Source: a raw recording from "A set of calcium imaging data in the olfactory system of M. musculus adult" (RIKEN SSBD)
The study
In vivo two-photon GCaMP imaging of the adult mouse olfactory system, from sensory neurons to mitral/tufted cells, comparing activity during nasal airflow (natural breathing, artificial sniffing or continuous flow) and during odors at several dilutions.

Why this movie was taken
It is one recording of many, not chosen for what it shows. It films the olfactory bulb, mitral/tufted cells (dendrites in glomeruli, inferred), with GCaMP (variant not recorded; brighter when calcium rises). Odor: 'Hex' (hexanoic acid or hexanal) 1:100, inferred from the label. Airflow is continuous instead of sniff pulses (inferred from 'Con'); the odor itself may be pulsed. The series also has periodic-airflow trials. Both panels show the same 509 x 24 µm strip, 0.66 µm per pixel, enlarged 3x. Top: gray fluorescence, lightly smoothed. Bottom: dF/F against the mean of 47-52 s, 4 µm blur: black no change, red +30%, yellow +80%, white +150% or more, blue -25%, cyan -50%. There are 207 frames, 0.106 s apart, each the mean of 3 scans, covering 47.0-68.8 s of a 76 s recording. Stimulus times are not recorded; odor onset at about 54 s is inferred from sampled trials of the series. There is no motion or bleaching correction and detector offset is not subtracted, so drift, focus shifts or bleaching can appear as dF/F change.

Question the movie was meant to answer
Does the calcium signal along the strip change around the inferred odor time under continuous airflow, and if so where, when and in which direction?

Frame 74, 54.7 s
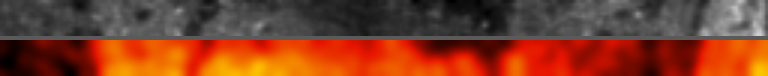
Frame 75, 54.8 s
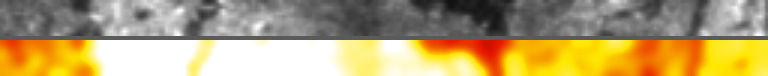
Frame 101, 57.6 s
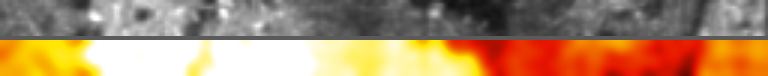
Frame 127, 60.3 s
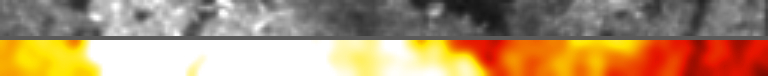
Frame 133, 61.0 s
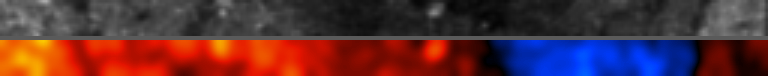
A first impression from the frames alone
One glomerular territory starts with the others at odor onset, then locks to the opposite half of every odor cycle. Seen: at 54.7 s the end territory rises in the same frame as the long half (about 46%), yet its later peaks (55.4, 55.9, 56.5, 57.0 s onward) fall when the others are lowest, and it makes a last rise near 60.6 s after their last peak. Inference: a simple fixed delay in sensory input does not easily give a simultaneous first rise followed by a half-cycle lag. Inhibition recruited by the first pulse, with firing as it wears off, or a changing balance of early (tufted) and late (mitral) firing, fits better. A caveat is that the end territory's own slow rhythm was due to rise at about 55 s and may have contributed to the first rise, although 46% exceeds its pre-odor peaks. The notes report a similar odor-induced phase shift in the periodic-airflow trials.

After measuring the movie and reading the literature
One glomerulus dims when odor pulses light others
In all four recordings of one strip of mouse olfactory bulb, one patch dims each time an odor pulse brightens its neighbors; in the two trials where this can be judged it first lit up no later than they did, and in the other two plain air pulses had brightened it almost in step with them.

Mitral and tufted cells carry the output of olfactory glomeruli. In this strip most territories brighten and dim together about every 0.6 s during odor. The first reader noticed that one end territory, beyond a dark boundary, starts with the others but then peaks when they are dimmest.

What remains untested comes first: no sensory-axon imaging, drug, dilution series or unaveraged scans were available, so the cause is open.

The antiphase is real in 4 of 4 trials of this strip: late in odor the end territory runs -170, -172, -138 and -148 degrees from the long half. Every pixel of the end territory is on the opposite side and no pixel of columns 0-690 is. Lateral motion is small. Detector droop fails too: the inverted signal grows with local brightness, and dark pixels elsewhere are in phase. Three-scan averaging is too short to invert a 0.6 s rhythm.

The early first rise rests on fewer trials. In both continuous trials it is far larger than any pre-odor rise and 25 to 59 ms ahead of the long half, with frames 106 ms apart, so 'not late' is the claim. Hex_33 has no strong slow rhythm, which removes the reader's caveat. In the two periodic trials the rise is smaller than ordinary air-pulse rises and says nothing about odor.

Opposition is present by the first trough: the end pauses while others peak and climbs as they fall. The first dip alone is within noise.

In 2 of 2 periodic trials air pulses excite the end territory about 40 degrees behind the long half; under odor it turns by roughly 160 to 195 degrees on a fixed clock while the long half moves 10 to 20. That resembles a change of sign, though relative to the long half it falls short of 180 degrees and drifts.

A pure delay would make the first rise late, and one slow filter cannot lag beyond 90 degrees. I favor sustained excitation with inhibition at each pulse. The nearest paper, PMC11908152, describes glomeruli whose output falls at high concentration. Against me, linear models did not support inhibition over the rivals: a step plus a 0.3 s delayed positive copy fitted the continuous trials better, and no double peaks appeared. Input that dips at each peak (PMC8059884), or early plus late firing, remains possible.

Odor-dependent phase is established (PMC7378796) and is the title subject of the probable source, Iwata et al. 2017, unread. This is a clean case of a known kind in one territory of one animal. Weaker odor should bring it back into step.

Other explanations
Sensory-neuron saturation, adaptation or depolarization block at each concentration peak, so that the input dips: same antiphase, early onset and last rise. Untested without axon imaging; PMC8059884 found most suppressive M/T calcium responses matched by lower glutamate input, which favors it. About 25%.
Two excitatory components: an early one at onset and a late (mitral) one about 0.3 s after each pulse. Fits the shoulder, the second rise, end peaks 0.26-0.36 s after A2 peaks and the step-plus-0.3 s-copy model. Against: the early component must lose its pulse modulation after onset. About 20%.
Pure fixed delay: under 2%; onset not late in 2 of 2 testable trials.
Slow indicator or integration: under 3%; lag exceeds 90 deg.
Detector droop or undershoot from the bright half: under 2%. Nearer territories and the darkest pixels elsewhere are in phase, and the end's antiphase amplitude grows with pixel brightness (r 0.57-0.75; darkest tenth 0.011-0.020, brightest 0.043-0.067).
Motion, focus or scatter: under 3%; small lateral shifts, abrupt boundary. Axial motion not measured; brightness-shift correlations before odor reached 0.45 in the periodic trials.
The end's slow rhythm as the source of the first rise: excluded by Hex_33.

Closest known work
Nearest: PMC11908152 (opened). M/T glomeruli whose response rises then falls with concentration, linked to sensitivity and inhibition. Same cells and method; it compares separate concentrations and models no within-pulse dynamics. Left as new: dimming at each odor pulse in one territory, with near-reversal from its air phase.
PMC7378796 (opened): odor advances putative mitral firing within the sniff; putative tufted cells are hyperpolarized just after inhalation. Same theme; the shift is about 60 ms in single cells, not half a cycle.
PMC8059884 (opened): glomerulus-specific input dynamics over inhalations; suppression usually matched in glutamate input. Supports an input-level rival.
PMC8578712 (opened): suppressive M/T responses survive GABA-B block and vanish with glutamate blockers. No antiphase pulses in passages read.
PMC6597857 (opened): suppression linked to single inhalations is rare (9% mitral, 2% tufted cell-odor pairs); it cites Economo et al. 2016 for more at 2 Hz, which was not found.
PMC9145232 (opened): M/T potentials follow 2 and 20 Hz odor pulses; GABA clamp alters coupling.
PMC6306510 (opened): faster sniffing and concentration shift M/T latency.
PMC3610170 (opened): phase words not found.

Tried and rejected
Duplicate frames, saturation, lateral motion, scatter, detector droop. Slow rhythm as cause of the first rise (Hex_33). Early onset in the periodic trials: withdrawn as odor evidence, because the rise is smaller than ordinary air-pulse rises. A first-cycle dip: withdrawn as a claim, since it is within noise; the second rise stands. Double peaks per pulse, expected if concentration crossed an optimum both ways: second harmonic only 0.05-0.10 of the first in the end territory against 0.19-0.28 in A2 and nb1, so none seen. Linear models could not separate delay from inversion; one best fit chose an implausible 0.6 s delay. Source-paper search failed.

Could the preparation of the movie have produced it? Three-scan averaging blurs timing by about 0.1 s, too little to turn in phase into antiphase at 0.6 s, but it does limit the onset leads. The dF/F display and choice of baseline cannot invert a raw-fluorescence rhythm; phases came from the gray panel. Unknown offset changes amplitudes, not signs. The excerpt of 47-68.8 s includes onset and offset. Unaveraged scans were not available.

